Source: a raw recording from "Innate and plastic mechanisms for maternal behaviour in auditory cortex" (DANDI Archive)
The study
Mouse pups away from the nest emit ultrasonic distress calls, and virgin females can come to retrieve them while co-housed with a mother and litter. The authors imaged calcium in excitatory or inhibitory neurons of the auditory cortex of female mice during tones, pup calls and tempo-altered calls, to ask how much call sensitivity is innate and how experience and oxytocin shape it.

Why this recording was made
It is one of many, across mice and stages. This C57BL/6 virgin was co-housed, tested for retrieval every 12 hours, and imaged here after retrieval had begun. Pup calls with changed intervals between syllables were played; the session name includes j1a, listed as a non-prototypical call. Sound times are not stored. One grey panel shows in vivo two-photon imaging of a calcium indicator (type not recorded) in excitatory neurons; a cell brightens as calcium rises with firing. The clip lasts 59.14 s (232 frames, about 0.26 s apart), from raw frames 49-282 of 1220. A 3-frame running mean (0.8 s) blurs fast events. Slight smoothing, fixed contrast, gamma 0.85; motion and bleaching are uncorrected, so movement or focus shifts can alter brightness. Scale and depth are not recorded; orientation may be rotated or mirrored. The excerpt was not chosen for its content and may be uneventful.

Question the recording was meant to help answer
How do excitatory auditory cortex neurons respond to pup calls of different tempo at this stage of maternal experience?

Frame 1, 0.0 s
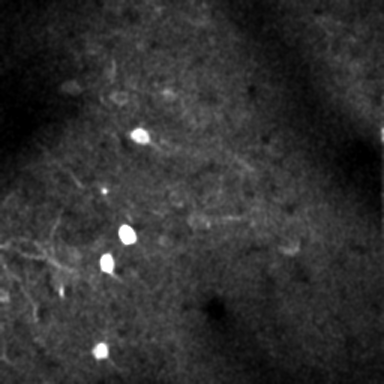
Excitatory neurons of the auditory cortex turn sound into spikes: thalamic and local inputs depolarise them, firing opens voltage-gated calcium channels, and the indicator in the cytoplasm brightens, then fades as calcium is pumped out and buffered. Local inhibition normally keeps this firing sparse; in awake rat auditory cortex a sound strongly drives fewer than 5% of neurons at any instant [PMC2214813]. In co-housed virgins, cortical responses to pup calls grow up to the onset of retrieval and can fall again a day later [PMC8387235]; here the call rhythm is varied in a virgin that has begun retrieving.

At this moment the population shows a few very bright cells in a faint network. Four compact somata are intensely bright, some with a short process emerging, while several other neurons are barely visible, a few as rings around a dimmer centre, as expected when indicator is excluded from the nucleus. All four bright cells sit at the display ceiling, so their filled-through look says nothing about the nucleus; recent firing and heavy indicator expression are both open. Dendrites left of the bright pair also stand out, and calcium there may be raised too. The diffuse neuropil glow pools many unresolved processes. The broad dark bands are probably shadows of overlying blood vessels, which hide any neurons beneath them. With no sound times, this frame serves as a reference, not proven silence.

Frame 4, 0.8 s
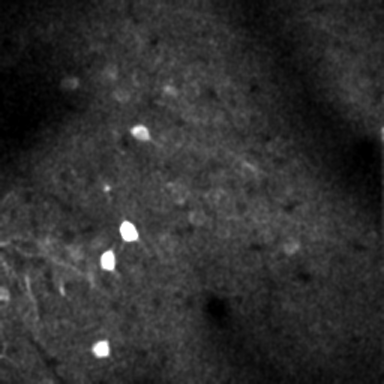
The uppermost bright neuron is losing calcium signal while the brain makes a small sideways slip, probably from a posture change or strain. The bright somata all move together, by only about a tenth of a soma width, and most of the dark unlabelled nuclei and faint rings around them stay recognisable. A slight depth change may come with the slip, but it is not large enough to replace one set of cells with another.

The uppermost neuron falls by about a quarter in 0.8 s, and its paler centre begins to show as it leaves the display ceiling. Steady fading in place suits calcium being pumped out and buffered after firing that began before the clip. The other three bright somata stay at the ceiling, so their calcium cannot be read.

Dendrites left of the pair, already visible at the start, persist, while a straight horizontal process beside a faint soma fades out. That process could be losing calcium, or, being thin, could leave focus with a very small shift. No neuron shows a rise that can be assigned to a call.

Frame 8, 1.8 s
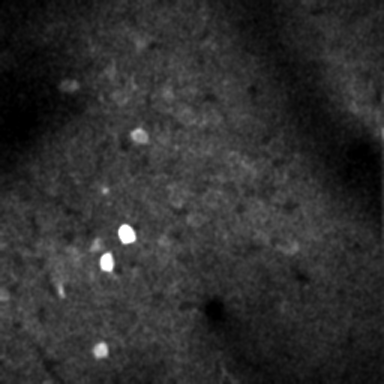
Calcium appears to be clearing from some neurons while it rises in another. The uppermost bright neuron keeps fading smoothly in place, losing its tapering process and showing a greyer centre as it leaves saturation. The lowest bright soma starts to drop at about 1.5 s. Both courses suit clearance after firing, each on its own schedule. The pair stays saturated, so its activity cannot be read.

Over the same second a small soma left of the pair brightens by about half, probably because it has begun to fire. The dendrites left of the pair fade almost completely, as they would if calcium were leaving branches that had been active. A thin dendrite could also leave focus, and the tissue is still settling sideways by a fraction of a soma width. Still, the unlabelled nuclei and faint ring-shaped neurons around these cells keep their pattern, so a large depth change cannot explain a rise in one cell beside falls in others.

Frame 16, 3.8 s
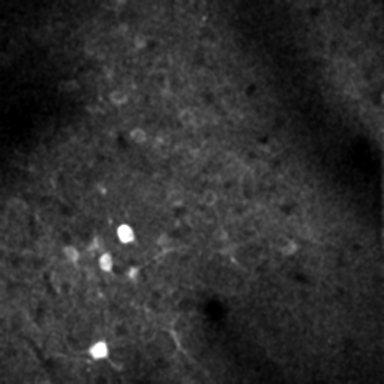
The lowest bright neuron probably fires a burst. It dims until about 2.6 s, then jumps back to the display ceiling within roughly half a second, and thin dendrites light up around it, as expected when spikes open calcium channels in the soma and invade its dendrites. Its position is unchanged, and the faint rings and dark unlabelled nuclei across the field hold their pattern, so a new depth is a poor explanation.

Other neurons follow their own courses. At about 3.6-3.8 s a second small soma with a long process brightens to the right of the pair, a candidate for another burst in soma and process together. The uppermost neuron keeps fading to a faint ring, and the lower cell of the pair drops below the ceiling and shows an uneven interior, both consistent with calcium clearance. Opposite changes in neighbouring cells are what independent firing would produce.

A branching dendrite also appears, beside the small dark vessel. It may carry its own calcium rise, although a thin branch could enter focus with a slight shift. With no sound times, none of this can be tied to a call.

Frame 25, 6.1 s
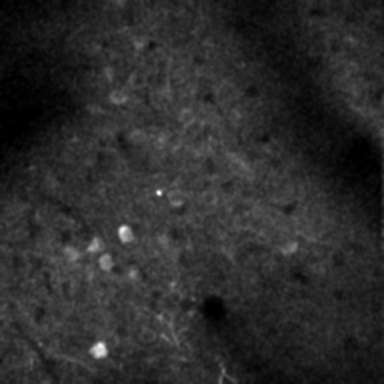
Calcium now clears from the starting pair while a smaller neuron beside it produces the first clear transient with both rise and fall. The small soma right of the pair peaks at about 4.3 s, more than three times its faint starting level, with its long process lit, then decays with a time constant near 0.9 s; the process is lost first. A fast rise and slower fall in place are what a short burst followed by calcium pumping and buffering would give.

The upper cell of the pair leaves the display ceiling at about 4 s and fades with a time constant near 2 s; the lower cell, already falling, fades alongside it, and the lowest bright neuron dims more modestly. Their outlines do not move, and the surrounding faint rings and unlabelled nuclei remain the same, so shared or overlapping clearance is the simplest reading. As the upper cell leaves saturation, its uneven interior becomes visible.

The dendrite beside the small vessel changes which branches are bright, a forked process emerges at the bottom edge, and an intense point appears beside a ring-shaped neuron. These could be local calcium rises, or thin processes shifting slightly in focus; one plane cannot decide.

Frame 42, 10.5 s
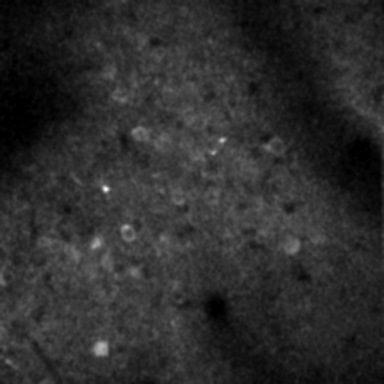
The pair finishes most of its decline while neighbouring neurons fire at different times. The upper cell of the pair loses its bright cap and becomes a clear ring by 10.5 s, as expected when cytoplasmic calcium falls in a cell whose indicator is largely excluded from the nucleus. Heavy nuclear filling is therefore unlikely there.

The lowest bright neuron, which had been dimming, brightens again by about 8 s, holds until about 9.2 s, then falls, consistent with renewed firing and clearance. The small soma right of the pair, nearly faded at 8 s, rises again at 9.2 s, and the small soma left of the pair rises at about 9.5 s. These repeat the earlier transients in the same places and strengthen the case for intermittent bursts, perhaps with some overlap in input.

An intense point above and left of the pair switches on between 9.2 and 10 s, with a curved neurite leading to it; a calcium rise in one process would do this. The field begins to slip sideways again after 9 s, slightly, so thin processes and newly seen faint rings late in this interval are less certain. No call response can be identified.

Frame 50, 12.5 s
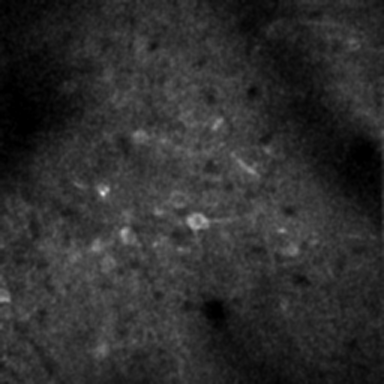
An excitatory neuron near the centre probably begins to fire as the brain slips and settles again. Its soma is faint at about 11.3 s and roughly doubles by 12.5 s as a bright ring, with a thin process running to the right, so calcium may be entering soma and process together. A faint soma with a horizontal process stood in this place at the start, so the cell was already within reach of the imaging plane rather than newly exposed.

The lowest bright neuron fades almost to background over the same time, a course that suits clearance of calcium after its last burst. The upper cell of the pair regains its bright cap by about 11.8 s and dims again, probably a small transient. A ring-shaped neuron at the upper right also brightens near 11.3-11.8 s and fades.

Movement cannot be dismissed here. The whole field has shifted by a fraction of a soma, the background pattern is less well matched than before, and a scatter of bright points and short neurites comes and goes within a second. Those thin profiles could be active branches or branches crossing the plane. The point left of the centre stays intense throughout. No change can be assigned to a call.

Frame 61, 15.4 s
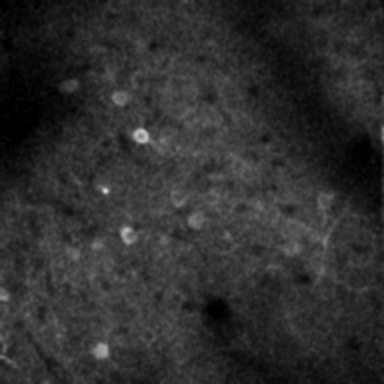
Three of the four neurons that were brightest at the start brighten together at the end of this interval, the best hint so far of shared firing. They are the uppermost neuron, the upper cell of the pair and the lowest neuron; the lower cell of the pair stays dim. All three climb between 14.8 and 15.4 s in their old positions. Common input could drive them, and a change in arousal is one possible source, because the brain has been moving over these seconds.

Movement is also the main caution. From about 13 to 15 s parts of the field slip by different small amounts and the background pattern loosens, then much of it realigns at 15.4 s, just as the cells brighten. A depth change may add to the rises, but it would not by itself explain why the fourth cell is left out.

Two somata at the upper left also brighten from about 13-14 s, early in the movement. The central neuron peaks near 12.8 s and then fades, losing its process, as calcium clearance would produce. Far to the right, a faint soma and a branching dendrite appear from about 14.3 s; firing or slight refocusing could show them. Without sound times, none of this can be called a call response.

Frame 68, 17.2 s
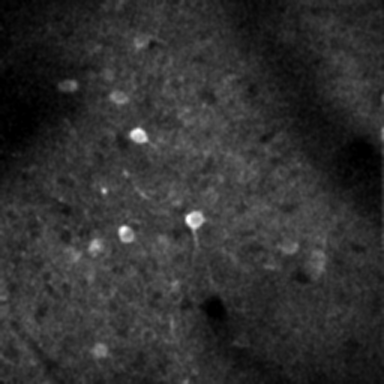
The central excitatory neuron gives the cleanest rise so far, and the tissue is settling as it does. Its soma is moderately bright until 16.6 s, then roughly doubles by 17.2 s along with a descending process already faintly visible from about 15.9 s. Its outline and position change little, so calcium entering soma and process during firing is the likely cause.

The three cells that rose together just before now follow separate time courses. The lowest soma peaks first and dims. The upper cell of the pair peaks at about 16.1 s and falls. The uppermost neuron reaches the display ceiling by about 15.8 s, with its process lit, and starts to ease by 17 s as the process recedes. Onsets within about a second and different decay times suit partly shared input followed by cell-specific spiking and clearance; saturation hides the nucleus in the uppermost cell, so its filled look is not evidence of sectioning.

The small soma left of the pair brightens from about 16.1 s. At far right, a broad pale soma brightens where the branching dendrite had been, possibly its parent cell. A curved neurite appears above and left of the central neuron at 17.2 s, from calcium or slight refocusing.

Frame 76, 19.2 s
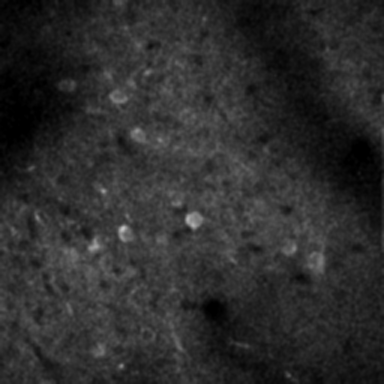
The central neuron's transient peaks at about 17.6 s and then decays with a time constant near 1.4 s, as calcium is pumped out and buffered. Its soma stays in place and its descending process fades with it, which fits clearance in both. The uppermost neuron falls at a similar rate to a faint ring, and the upper cell of the pair falls more slowly. The faint rings and unlabelled nuclei around them have returned to a steady pattern, so defocus is unlikely to be dimming all these cells.

At far right, the pale soma brightens to about three times its starting level by 18.1 s, with curved dendrites extending from it, then fades over the next second or so with most of those dendrites lost. Their continuity supports the guess that it is the parent of the earlier dendrite, and firing could light soma and dendrites together. A curved branching dendrite beside the small dark vessel brightens and fades almost in step. It could belong to another neuron sharing input, or a slight shift in depth could favour both; thin branches alone cannot settle this. No call response can be assigned.

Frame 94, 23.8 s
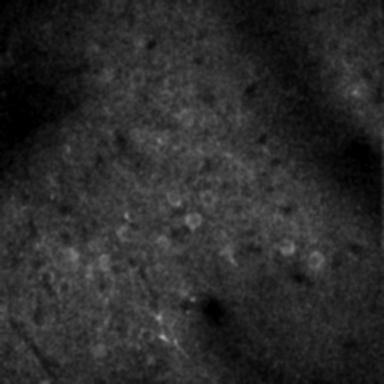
Several neurons take turns firing on a nearly steady background. The far-right pale soma, which had faded, brightens again between 20.5 and 21.5 s, holds until about 22.4 s, then decays to a ring with a time constant near 1.2 s, while its left neighbour hardly changes. A second transient in the same cell, with its processes relit, suits renewed firing.

The lower cell of the starting pair, faint since about 10 s, rises as a bright ring from 19.5 s, peaks near 21 s with a descending process, and fades, a course expected for a burst and clearance in a cell with a dim nucleus. An intense point just above the pair's upper cell then peaks at about 22 s.

The dendrite beside the small vessel brightens with the far-right soma for a second time and shows a fork by 22.3 s, then gives way to separate bright segments by 23.6 s. Repetition makes shared input plausible, but a small return to the same depth could also reveal a thin branch, and the change to segments could be different processes becoming active.

The central neuron finishes its decline by about 22.3 s and recovers only slightly by 23.8 s, too little to call a burst. No call response can be assigned.

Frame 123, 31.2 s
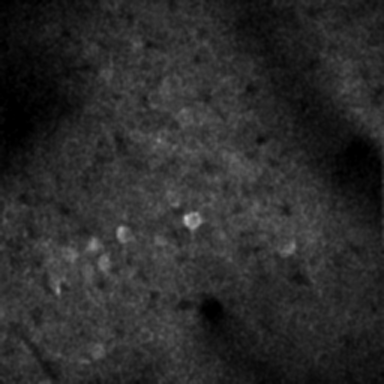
Individual excitatory neurons now give the clearest signs of firing so far, because each brightens in place while many neighbours and vessel shadows hold steady. A lower-left neuron flares within about half a second to a peak near 24.5 s, showing a short process, then decays with a time constant near 0.9 s, as expected when a burst admits calcium that is then cleared. At 28.6-28.9 s the two cells of the starting pair and the neuron near the bottom brighten together, each to about twice its resting level; all three fade over the next two seconds or so.

A short neurite at the far left of this group also brightens more than threefold, starting before the trio and peaking with it at about 28.6 s. It may be a dendrite receiving or carrying related activity. By 30-31 s a small soma beside the pair brightens with a few short processes near the bottom cell.

The central neuron is faint at 28.7 s, then becomes a bright ring with a descending process by 31.2 s, as those cells dim. This repeats its 17.2 s appearance and strengthens the case for firing then. Staggered peaks suggest sparse activity, with the trio possibly sharing input. The far-right soma simply continues its decay. The trio's trigger, a call or spontaneous input, is unknown.

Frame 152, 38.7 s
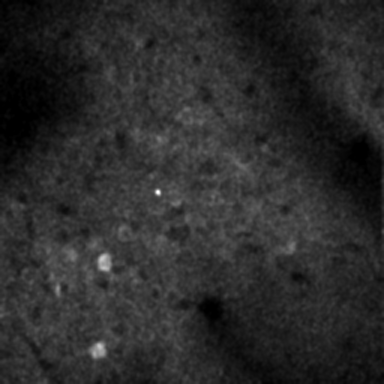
Different excitatory neurons take turns being active, as sparse cortical firing would produce. The central neuron peaks at about 32.3 s, then decays with a time constant near 1.8 s and is faint by 35 s, a course that suits calcium clearance after a burst. It does so in place, among faint rings and unlabelled nuclei that keep their pattern.

The lower cell of the starting pair makes a small rise at about 34.3 s, settles, then brightens more than twofold within about half a second to peak near 36.8 s with a short process, and stays fairly bright to 38.7 s, while the ring-shaped upper cell barely changes. The soma near the bottom flares about 1.5 s later, between 37.4 and 38.3 s. These are two members of the earlier trio, now brightening one after the other without the third, which weakens the case for a fixed shared input.

A straight neurite right of the upper centre flashes at about 37.6 s between the two bursts, where a neurite was also seen near 12.3 s, and an intense point appears near the centre by 38.7 s. Local calcium rises in processes could do this; for such thin profiles a slight focus shift remains possible. Whether a call drove any cell remains unknown.

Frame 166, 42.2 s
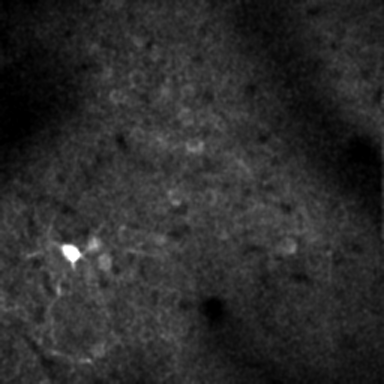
One lower-left excitatory neuron gives the strongest evidence of firing so far. Its soma is a faint patch until about 41.4 s and reaches the display ceiling within roughly half a second, as several dendrites emerge around it. Spikes that open calcium channels in the soma and invade the dendrites would light both together. Its two nearest neighbours keep their places and hardly change as it rises, so a focus change is unlikely, although saturation hides the full size of the rise.

One of those neighbours had fired earlier. The small soma between this cell and the starting pair about doubles between 38.3 and 39.5 s and then stays bright, as sustained spiking would produce. Several short processes at the far left, and a curved one near the bottom soma, are bright at about 39.5-40.5 s, some of them where short processes accompanied this soma's rise near 30 s. They may be dendrites of coactive cells.

The two somata that flared before both fade in place, the bottom one losing about half its rise by 39.9 s and most of it by 42 s, which suits calcium clearance. The bright point near the centre decays by about 40.5 s. A crescent-shaped soma above centre brightens briefly at 41.5-42 s. Whether a call triggered any of this is unknown.

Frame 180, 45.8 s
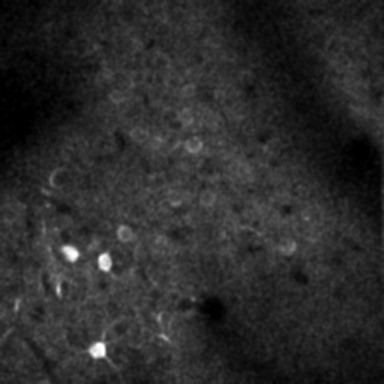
Two lower-left excitatory neurons, the pair that flared one after the other around 37-38 s, now brighten in step twice, so shared input looks more plausible than I last allowed. The soma beside the strongly active cell more than doubles by 42.9 s as the one near the bottom nearly doubles. Both ease by about 44.5 s, then climb again from 45 s. By 45.8 s the bottom cell is near the display ceiling and its radiating dendrites are visible, as if calcium entered soma and dendrites during firing. The long-active neuron stays saturated until about 45 s, dimming only at the end, so prolonged firing or slow clearance cannot be separated.

The small soma above these cells fades steadily after 43.4 s, ending its own period of activity, and the long-active cell's dendrites fade. Short bright segments near the small dark vessel appear by 43.5 s, where segments were seen at 23.6 s, and a crescent-shaped profile emerges at left by 45.8 s. These thin processes may carry calcium or shift slightly in focus, but the steady pattern of faint rings and unlabelled nuclei makes a focus origin unlikely for the somatic rises. Whether calls supplied the shared drive is unknown.

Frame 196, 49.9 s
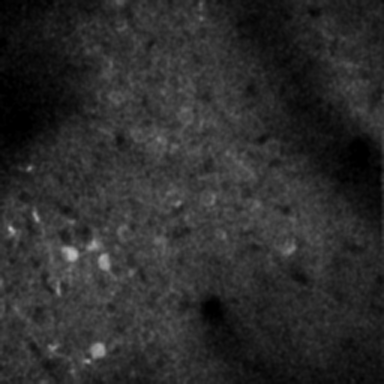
The three lower-left excitatory neurons now follow separate courses, which suits individual bursts and calcium clearance better than one shared drive. The soma beside the long-active cell fades from 46.0 to about 47.6 s, brightens by half again at 48.6 s, then dims by 49.9 s. The long-active cell falls below the display ceiling by 46 s, recovers partly at about 47.5 s, and then fades steadily. The bottom cell peaks at 46.0 s and declines, with only a small pause near 48 s. All three stay in place, so each probably adds spikes at its own times while calcium clears between them. Their offset peaks weaken the case for one drive shared throughout, though the joint peak near 46 s allows input in common at times.

At the end, the small soma between the two upper cells almost doubles between 48.6 and 49.6 s, and short neurites at far left and near the bottom cell appear with it. The same soma was accompanied by short processes in these places near 40 s, so they may be branches of cells that tend to be active together. A small return in depth could also repeat such a set, but the faint rings and unlabelled nuclei show no matching change. No call can be linked to the renewed burst.

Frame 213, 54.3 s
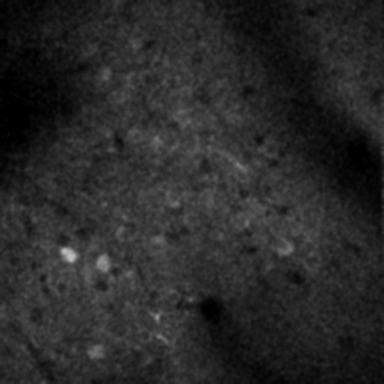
Two neighbouring lower-left excitatory neurons probably fire again, one starting before the other. The right-hand cell of the upper pair brightens from 50.1 s to a first peak at about 51.1 s while its left-hand partner dims slightly and the small soma between them eases only a little. The partner then jumps to near the display ceiling by 52.1 s, when the right-hand cell rises again and shows a short process. Staggered onsets suit separate bursts, with the second rise perhaps sharing input. Both ease by 53.5 s, the right-hand cell faster, as calcium is probably cleared. The bottom neuron fades throughout, so this is again not a drive shared by all three.

The right-hand cell shows a paler interior when bright, as expected where indicator fills the cytoplasm but not the nucleus. The small soma between the pair decays smoothly from about 51.5 s, and the neurites at far left fade as its activity ends. By 54 s forked segments reappear beside the small dark vessel. The tissue slips sideways a little at about 54 s, so focus may affect such thin processes, but the pattern of faint rings and unlabelled nuclei is otherwise steady. Whether calls triggered either burst is unknown.

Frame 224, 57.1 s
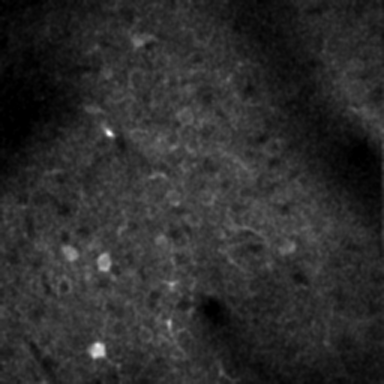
The bottom excitatory neuron probably fires again, in two steps. Its soma stays dim until 54.8 s, nearly doubles by about 55.6 s, eases, and climbs again to 57.1 s, while the left-hand cell of the upper pair decays. Rises in one cell held in place suit calcium entry during two bursts.

Near the top, a soma and its processes give a clear transient: from a faint trace the cell rises almost threefold within about half a second to peak at 55.2 s, then decays with a time constant near 1.2 s. Fast onset, slower decay and joint lighting of soma and processes are the signature of firing followed by calcium clearance. A straight neurite nearer the centre brightens at almost the same time, as one did near 37.6 s, perhaps a dendrite of a coactive cell.

The right-hand cell of the pair dims until 56.1 s, then brightens by about a third to a half by 57.1 s as its left-hand partner stays dim. Its rim and darker centre are expected for a nucleus without indicator, so that outline is no argument against firing. Later, forked processes beside the small vessel return and an intense point emerges upper left; calcium or a slight focus change could show these. Whether calls contributed is unknown.

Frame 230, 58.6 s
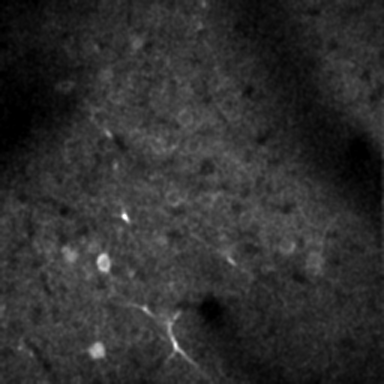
The right-hand excitatory neuron of the lower-left pair probably fires again. Its soma dims until 57.8 s, then brightens by about three quarters to 58.6 s. Its left-hand partner and the bottom cell both rise slightly to about 57.5 s and then fade, as they would if clearing calcium after a small burst. The right-hand cell's rim and darker centre are already visible at its dimmest, so its brightening does not depend on exposing the nucleus, and firing is the likely cause.

Beside the small vessel, the forked processes join into one branching dendrite by 57.9 s, brightest around 58.3 s. At far right, the pale soma nearly doubles to a peak near 58.0 s and eases, and an intense point rises above the lower-left pair. These three were also bright together near 22 s, in the same places. Input shared by a few neurons and their branches could bring them back together. A small return to the same depth is a real rival for the thin branches, because the faint background also shifts slightly toward its earlier pattern, although most rings and unlabelled nuclei are unchanged. No call response can be assigned.

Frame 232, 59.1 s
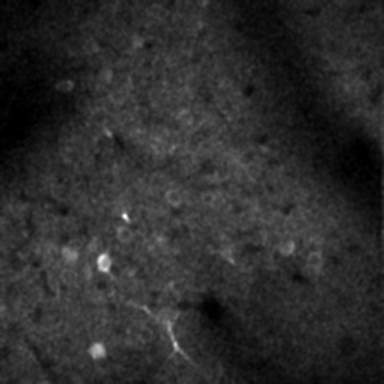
The excitatory neurons show no clear new burst in this last half second. The far-right pale soma continues to fade, becoming a ring with a dim nucleus, and the dendrite beside the small vessel and a short neurite near the centre fade too, all about a second after peaking, as calcium clearance would produce. A faint ring-shaped neuron just below the intense point is the upper cell of the starting pair, now at its resting level after its saturated start. Another dim soma sharpens at upper left beside the vessel shadow; it could be a small calcium rise or slight refocusing.

The right-hand cell of the lower-left pair stays bright, so its rise has levelled off, as slow clearance or continued spiking would produce. A short process extends from its lower edge, as in several of its earlier bursts. The bottom cell dims slightly but stays bright, and the left-hand partner is dim.

The clip ends with sparse, staggered bursts as the best-supported activity, and without sound times it cannot show whether call tempo shaped them.

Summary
Excitatory neurons in auditory cortex fire when synaptic input outweighs inhibition. Calcium enters, brightens the indicator, and is then cleared. At 0.0 s four somata were intensely bright. Three faded strongly by 10.5 s, each at its own time, with decay constants of about 2-3 s where measured; the lowest fired again before it too faded. I first blamed focus for most of this, but the same faint rings and unlabelled nuclei stay visible from start to end. The brain slipped sideways by a fraction of a soma width at 0-1 s and 10-16 s, when some depth change is possible; otherwise the imaging plane was nearly steady. Only thin processes remain hard to read.

Most somatic changes therefore look like calcium transients: rises of about half a second to a second, slower decays of about 1-4 s, and no change of place. Three of the four starting neurons brightened again together at 15-16 s. The central neuron fired near 17.6 and 32.3 s, the far-right soma near 18, 22 and 58 s, and a top soma at 55.2 s. Lower-left neurons were repeatedly active from 24 s: a flare at 24.5 s, a trio at 28.7 s, staggered flares at 37-38 s, a saturated cell from 42 s, three bright cells at 45.8 s, and further rises at 51-58.6 s.

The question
The movie does not answer the question. Excitatory neurons clearly differed in when they were active, and only a few were bright at once, as expected from the sparse firing known in awake auditory cortex [PMC2214813]. But sound times are missing, so no rise can be assigned to a call, a tempo or silence, and spontaneous firing explains them equally well. No field-wide response stands out, although unaligned, weak or brief responses could be missed through averaging and saturation. One animal at one stage also cannot show an effect of maternal experience; in other co-housed virgins cortical call responses rose up to retrieval onset and fell a day later [PMC8387235]. Aligning corrected traces to call onsets across repeated trials, tempos and stages would be needed.

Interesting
1. Lower-left neurons form changing partnerships. At 28.7 s the starting pair and the bottom cell rose together; at 45.8 s the bottom cell and the pair's lower cell were bright with a different neighbour, while the pair's upper cell rose only slightly. After 20 s the bottom cell and the pair's lower cell covary (correlation 0.56) more than time-shifted copies do, yet they also peak apart. They might share some input without forming a fixed ensemble. Confidence is high for repeated activity, low to moderate for shared input. Test with more recordings of the same cells, then paired recordings or holographic stimulation.

2. The two broadest co-activations, at 0.0 s and 15-16 s, both accompany the periods of greatest brain movement. Arousal or movement might recruit the same neurons, since three of the four take part both times. Confidence is low to moderate, because depth may also change slightly then. Test using the raw frames before 49, a structural marker, and pupil or movement tracking.

3. The far-right soma, the dendrite beside the small vessel and a point above the starting pair brighten together near 22 and 58 s. They may share input. A small return to one depth is the rival, because the faint background also resembles itself slightly at those times. Confidence is low. Test with a z-stack to trace the dendrite and with imaging of several planes at once.

